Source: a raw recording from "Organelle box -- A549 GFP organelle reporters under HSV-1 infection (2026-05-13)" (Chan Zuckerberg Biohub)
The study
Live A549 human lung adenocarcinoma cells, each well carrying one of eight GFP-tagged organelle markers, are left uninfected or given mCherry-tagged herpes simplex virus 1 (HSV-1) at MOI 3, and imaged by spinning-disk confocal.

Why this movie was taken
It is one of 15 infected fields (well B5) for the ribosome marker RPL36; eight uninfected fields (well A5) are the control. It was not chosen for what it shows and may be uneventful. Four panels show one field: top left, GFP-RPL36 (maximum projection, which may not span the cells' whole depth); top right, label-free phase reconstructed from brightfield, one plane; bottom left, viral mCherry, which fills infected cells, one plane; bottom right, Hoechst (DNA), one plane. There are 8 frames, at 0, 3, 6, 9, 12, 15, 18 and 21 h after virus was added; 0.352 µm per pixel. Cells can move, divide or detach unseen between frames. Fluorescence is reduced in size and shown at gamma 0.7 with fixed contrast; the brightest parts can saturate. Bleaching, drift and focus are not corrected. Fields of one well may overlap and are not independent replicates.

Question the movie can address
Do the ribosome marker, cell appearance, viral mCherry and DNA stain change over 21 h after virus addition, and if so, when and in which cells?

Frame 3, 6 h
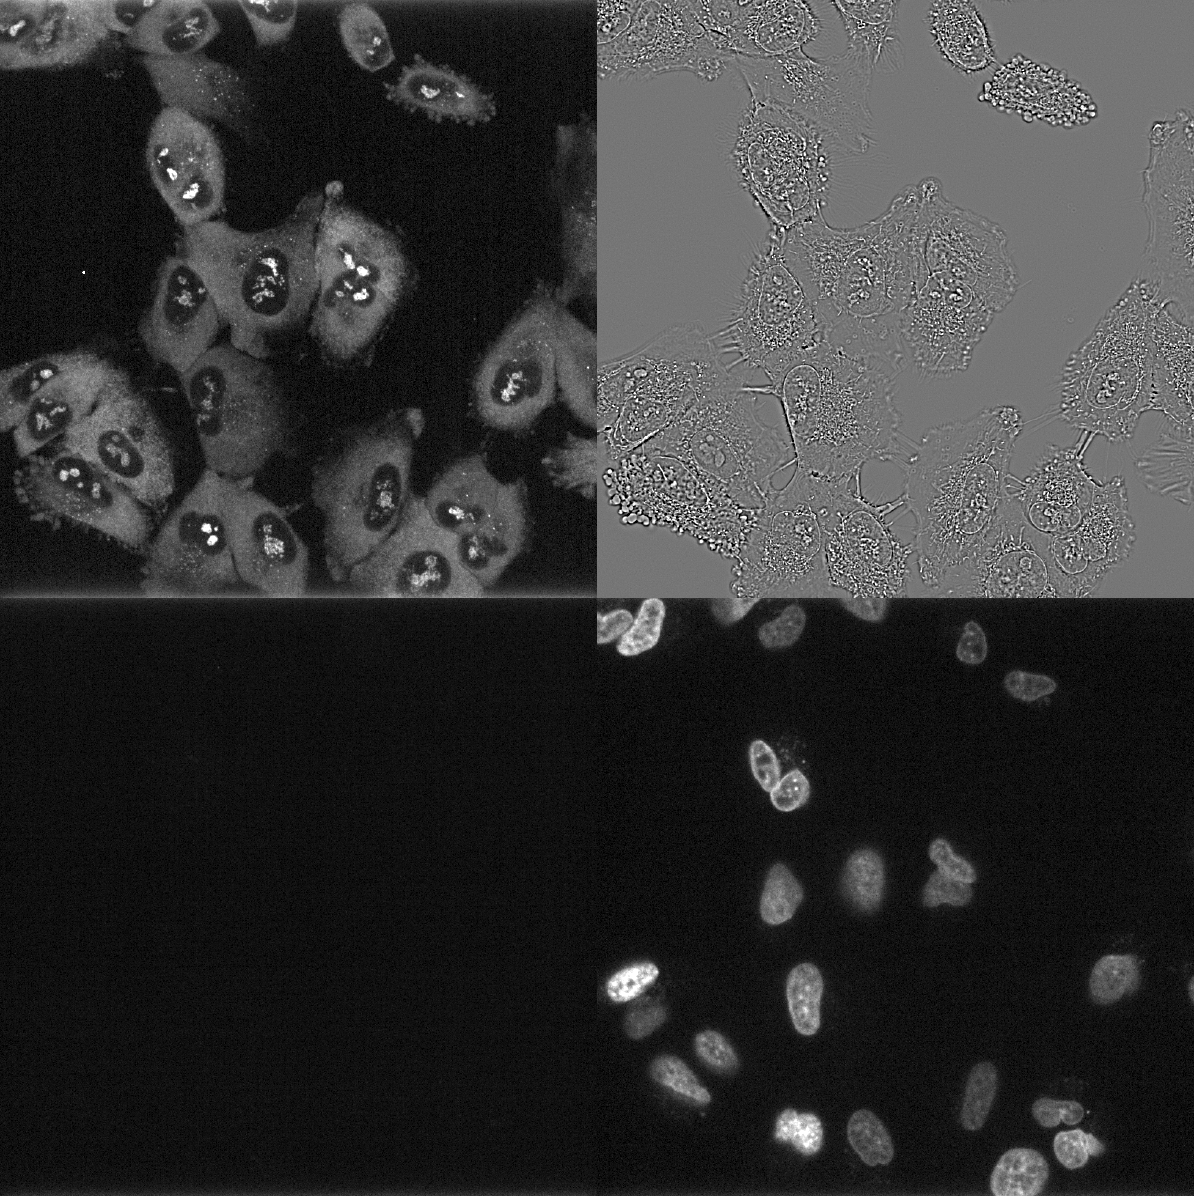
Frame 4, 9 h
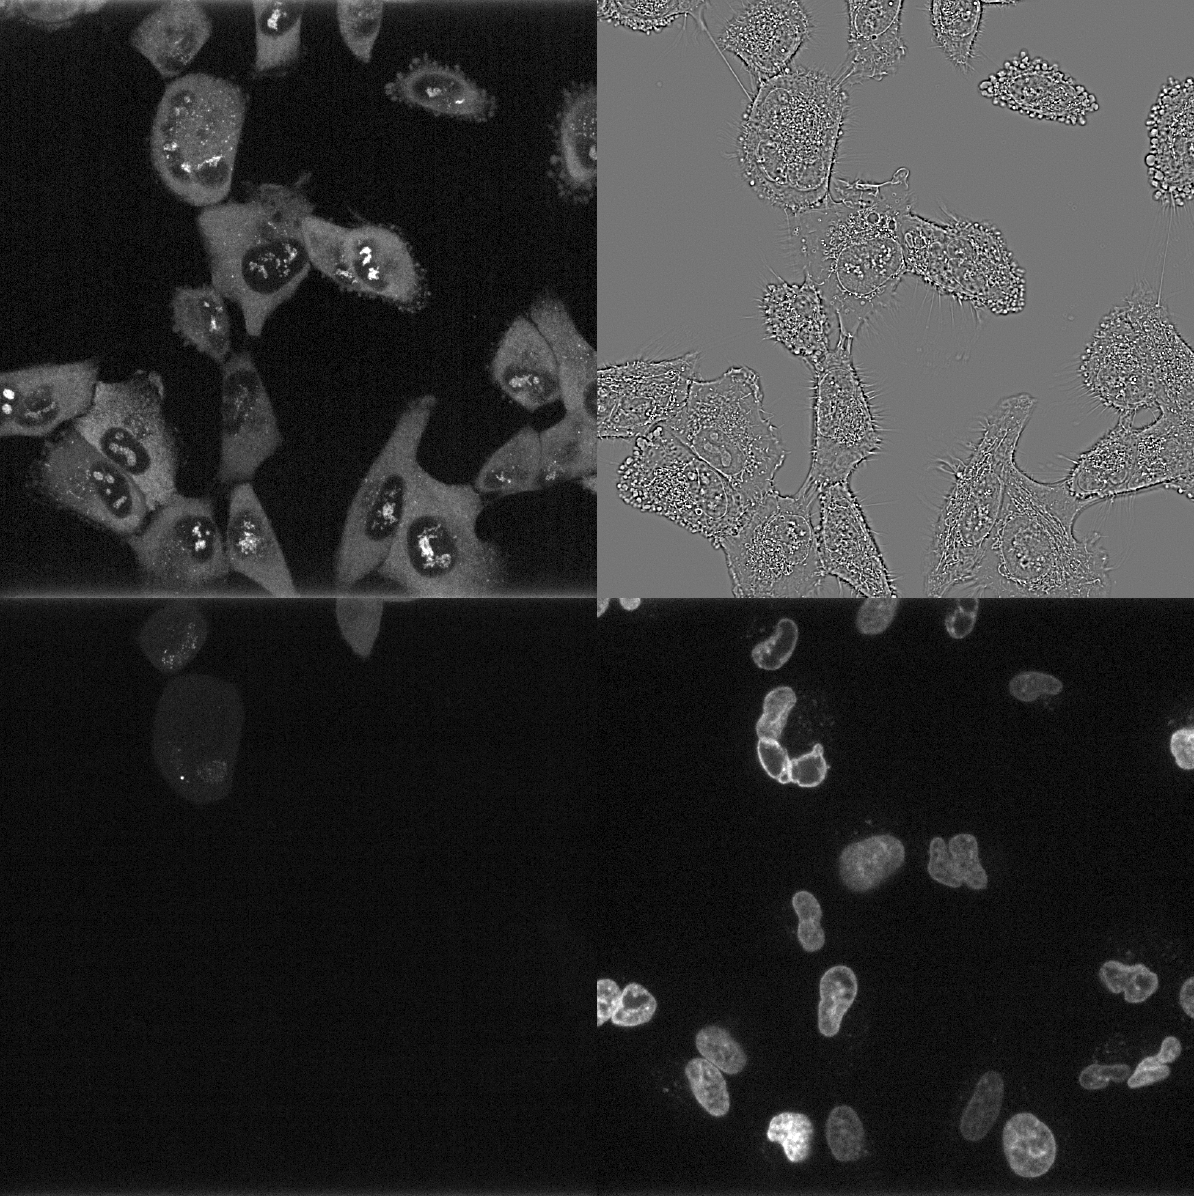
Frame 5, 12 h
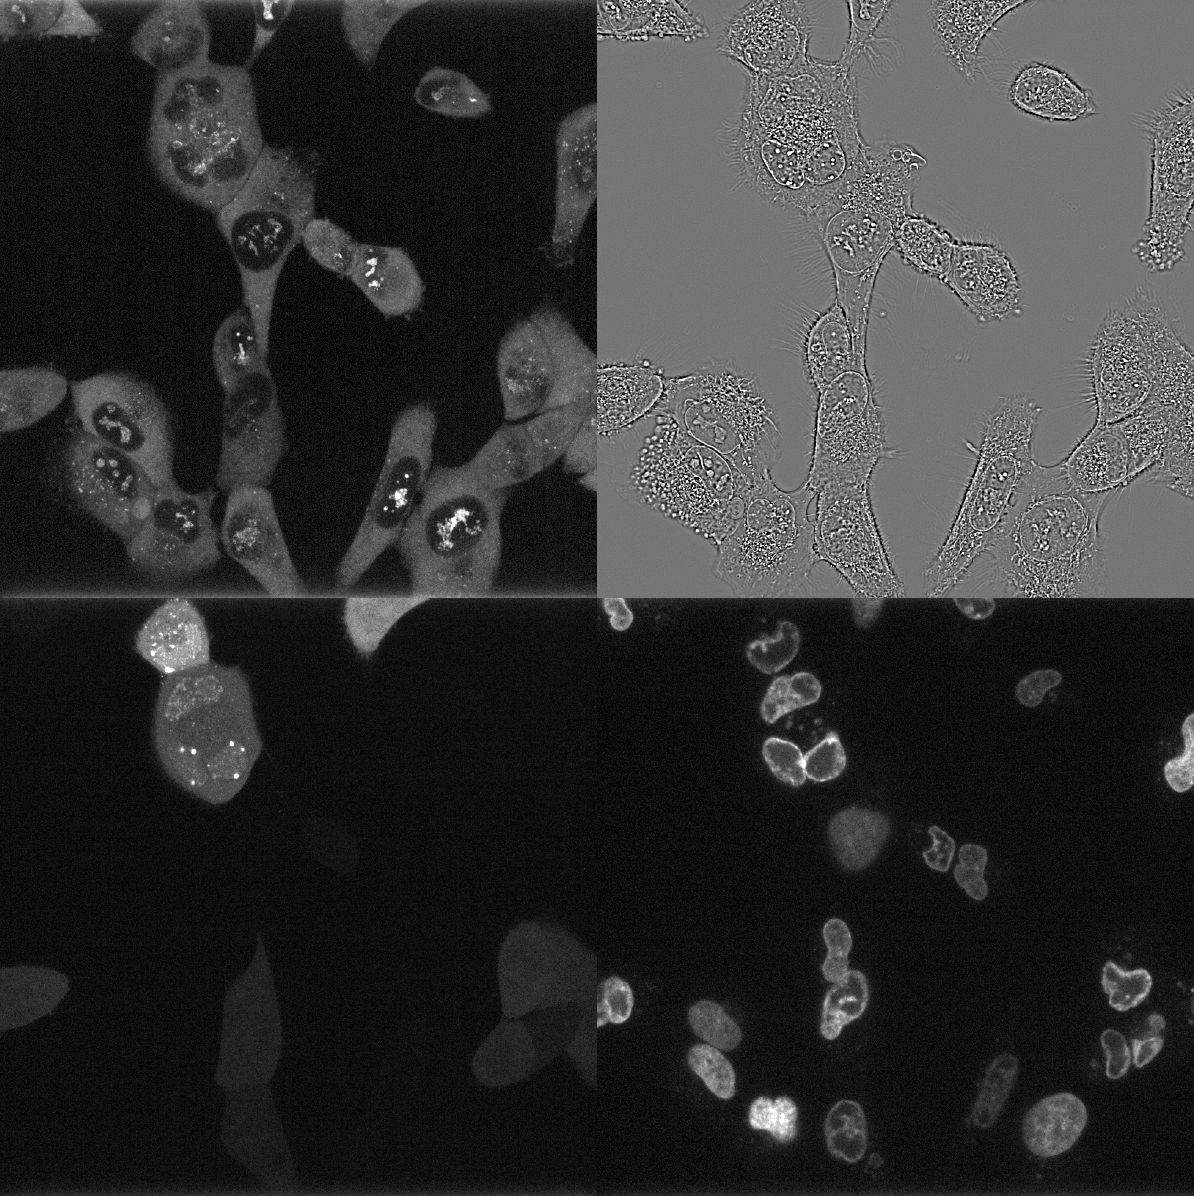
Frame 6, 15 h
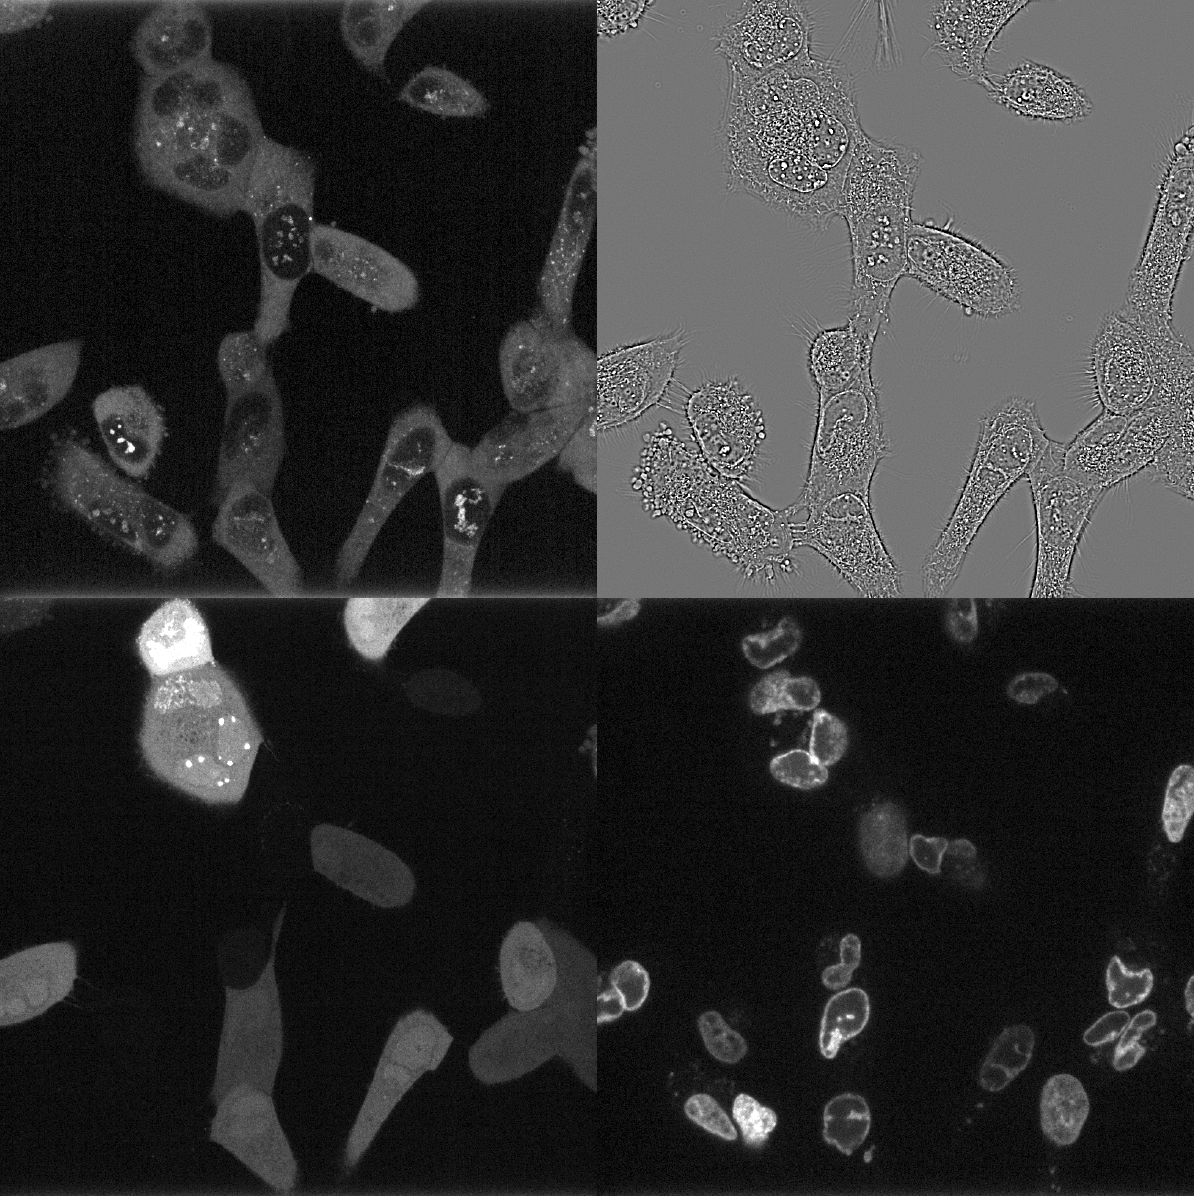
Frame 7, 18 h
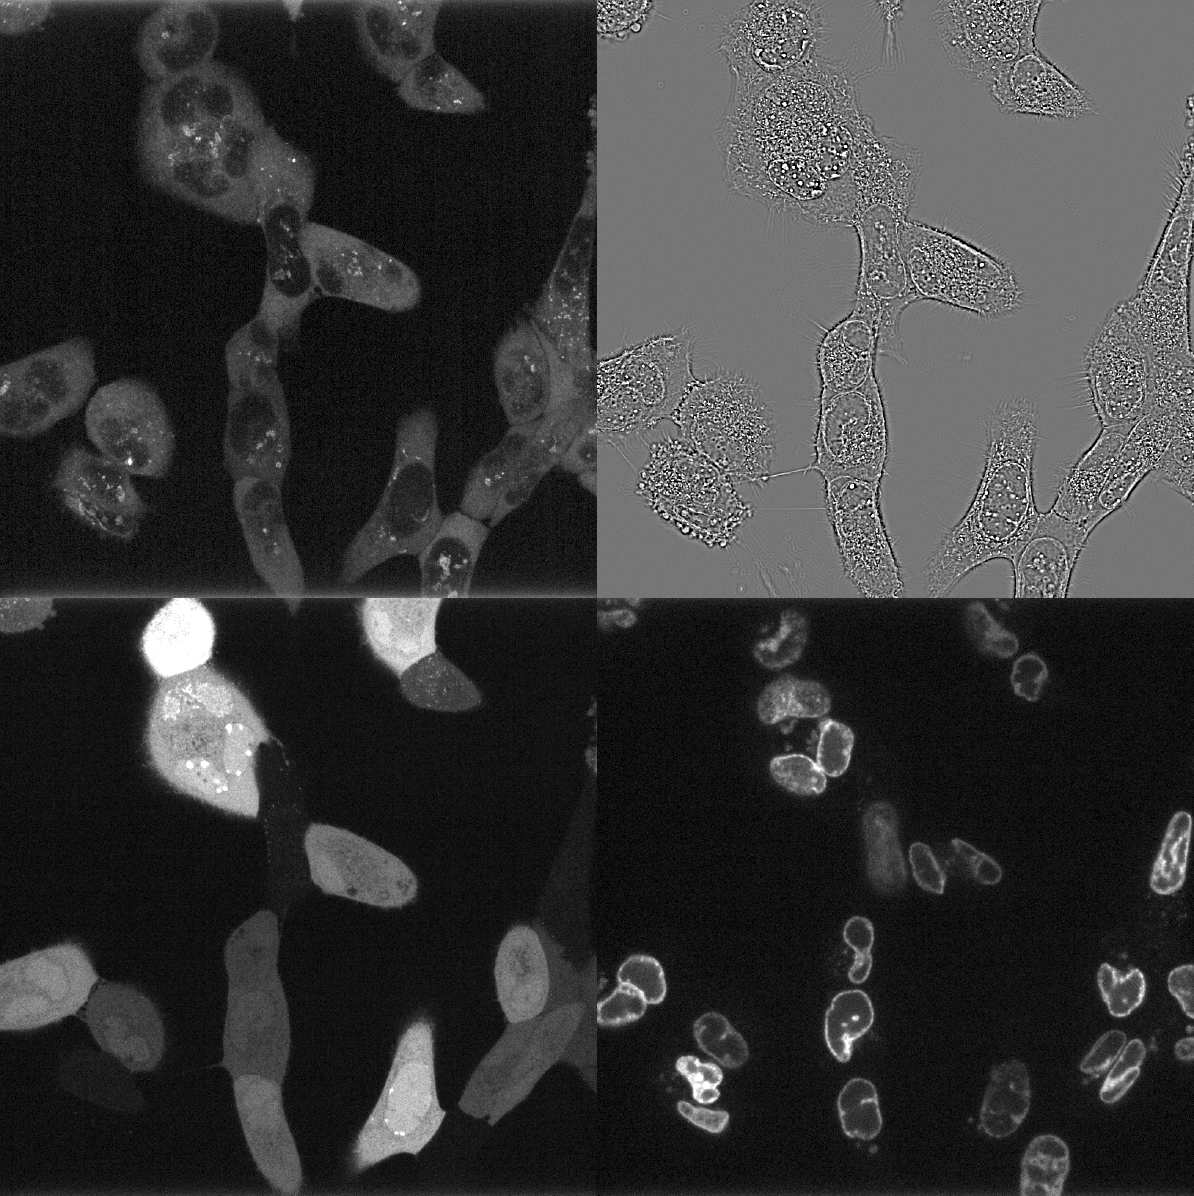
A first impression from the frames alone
Nucleoli condense into compact, bright RPL36 spots in the last frame before they collapse. Seen: in several cells that turn on at different times, lobed nucleoli become small, rounded, very bright RPL36 spots in the last frame before nucleolar signal falls to arcs, scattered foci or almost nothing. The repeat at 9, 12 and 15 h makes a common time-dependent cause such as bleaching unlikely. Known: blocked RNA polymerase I makes nucleoli round up and compact. Inference: infection may first stall ribosome assembly or export, concentrating large-subunit intermediates, and only then displace or dissolve the nucleolus. That is a two-step failure, not passive squeezing alone. Main alternative: contracted cells are thicker, so the projection looks brighter.

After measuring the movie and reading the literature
Nucleoli rarely brighten and condense before collapse
In herpes-infected lung cells, nucleoli (where ribosomes are made) shrank and then lost their ribosome-protein signal around when the viral red protein appeared, but only 5 of 43 tracked nuclei became both brighter and more compact in the frame before that red signal, close to the 25 of 252 steps seen in uninfected cells.

Against the finding first: in the last frame before viral mCherry appeared, only 5 of 43 tracked nuclei had nucleoli both brighter and smaller than in the frame before, against 25 of 252 steps in uninfected cells. The tests of the proposed mechanism (nascent rRNA, export, polymerase I activity, cell height) cannot be run on these movies.

In the two uninfected fields, RPL36 marks smooth bright nucleoli that persist to 21 h. In the four infected fields measured, nucleoli become patchier and smaller, and their RPL36 falls to arcs, dots or almost nothing near mCherry onset.

Of the four cells named by the first reader, one fits clearly. The lower-left nucleolus doubles its peak and halves its area at 15 h before mCherry is seen, then fades by 21 h. The left-edge cell probably fits, but its earlier state is uncertain at the frame border. The triangular cell brightens while its bright area expands. The upper column cell does not brighten in its last frame.

Across 43 tracks the peak changes by x0.94, as in controls (x0.95), and roundness does not rise. Only 2/43 become brighter, smaller and rounder, against 13/252. Area does shrink, in 32/43 tracks and in the median of all four fields (x0.83 against x1.00), and did so in earlier steps too. The method detects the clear case and the later loss (38/43 fall at onset), so its negative carries weight. It does not exclude a true rate near 25%, or a phase shorter than 3 h.

Some measurements go the other way. Contrast to cytoplasm rises (x1.34), and contrast-up-with-shrinkage occurs in 16/43 against 22/252. Much of that is a dimming cytoplasm ring that includes background; with an upper-quartile ring it is 8/43 against 24/252 (p=0.11), but 11/54 before RPL36 collapse (p=0.03). Peak rises above 1.25x are 11/43 against 37/252 (p=0.11). Nuclei within a field are not independent.

Maximum projection, saturation and display could produce or hide individual bright frames: contraction or tilt can overlay nucleoli, and the brightest spots clip. They do not readily explain the loss, which is absent in controls handled the same way.

The best reading is gradual shrinkage then loss, with a few bright cells noticed among normal variation. Cause is untested. The nearest paper opened, PMC12204162, already reports relocation of ribosome-biogenesis factors and RPL3 in HSV-1 infection; PMC3019417 reports nucleolar protein dispersal. What is left as new is only the live single-cell RPL36 timing; the compact bright step is not established.

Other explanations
1. Brief genuine compaction phase, mostly missed at 3 h spacing. For: lower-left and probably left-edge cells; smaller half-max area; contrast-based count 16/43 vs 22/252. Against: no rounding, no general rise in peak, integrated signal falls (x0.82); brightening and shrinkage are uncoupled in the triangular cell. About 20%.
2. Geometry: contracting cells bring more nucleolus into the projected range, overlap nucleoli in one line of sight, or tilt the nucleus. For: the lower-left cell is small and spiky at 15 h. Against as a general cause: peak change does not track nuclear area change (rho 0.17, p=0.28), but nuclear area is a weak proxy and cell height cannot be measured. May explain individual jumps; compatible with the main explanation.
3. Bleaching or drift as cause of the collapse: unlikely, control nucleoli keep their peak (x0.95 per step) and remain visible to 21 h.
4. Cytoplasm dimming mimics nucleolar brightening. Supported for the contrast measure: ring x0.75, upper-quartile ring x0.85.
5. Two-step failure from stalled large-subunit assembly or export: not testable here; general compact-and-bright premise not met. About 5 to 10%, within rival 1.

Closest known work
Nearest opened: PMC12204162 (passages read). HSV-1 moves ribosome-biogenesis factors, RPL3 and 5.8S rRNA into VICE domains by 8 h with a defect in ribosome supply. Same: nuclear large-subunit protein is relocated during infection. Differs: fibroblasts at fixed times; no single-cell pre-collapse series in the passages read. 
PMC3019417 (opened in full): UL24 disperses nucleolin and B23; fibrillarin, UBF and RNA polymerase I are also redistributed. Same: nucleolar disassembly. Differs: other proteins, no compact phase mentioned. 
PMC9385865 (opened, passages): CX-5461 makes nucleoli small, round and compact; supports the reader's premise on polymerase I block; no virus. 
Not opened: PMC2885023 (UBF in HSV-1 replication compartments); PMC9412354 (KSHV nucleolar destruction); Besse and Puvion-Dutilleul 1996, seen only as a reference title on intranuclear retention of rRNA in HSV-1 infection. 
Left as new: at most the RPL36 live single-cell timing relative to mCherry; the compact bright step is not established.

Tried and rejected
- Nucleolus/cytoplasm contrast as proof of brightening: positive (16/43 vs 22/252) but the ring dims and takes in background; 8/43 vs 24/252 with an upper-quartile ring. The contrast rise also vanishes at mCherry threshold 0.1 (x0.79, x0.89).
- Alignment to RPL36 collapse: 54 tracks, prior peak step x0.96, area x0.62; brighter-and-smaller 8/54. Selected on a fall, so biased.
- Well-linked tracks only (nuclear area ratio 0.75 to 1.33): 5/37 vs 22/207; peak x0.94 vs x0.96, area x0.77 vs x1.00.
- Pairs without saturation: peak x0.90, area x0.84, n=23; this removes some bright cells.
- Clock-matched: controls up to 15 h 21/164.
- Onset thresholds 0.025 to 0.1: median peak ratio 0.80 to 1.01, no general rise.
- Not possible here: cell height, z stacks, finer time steps, rRNA label. Only 4 of 15 infected and 2 of 8 control fields were measured.

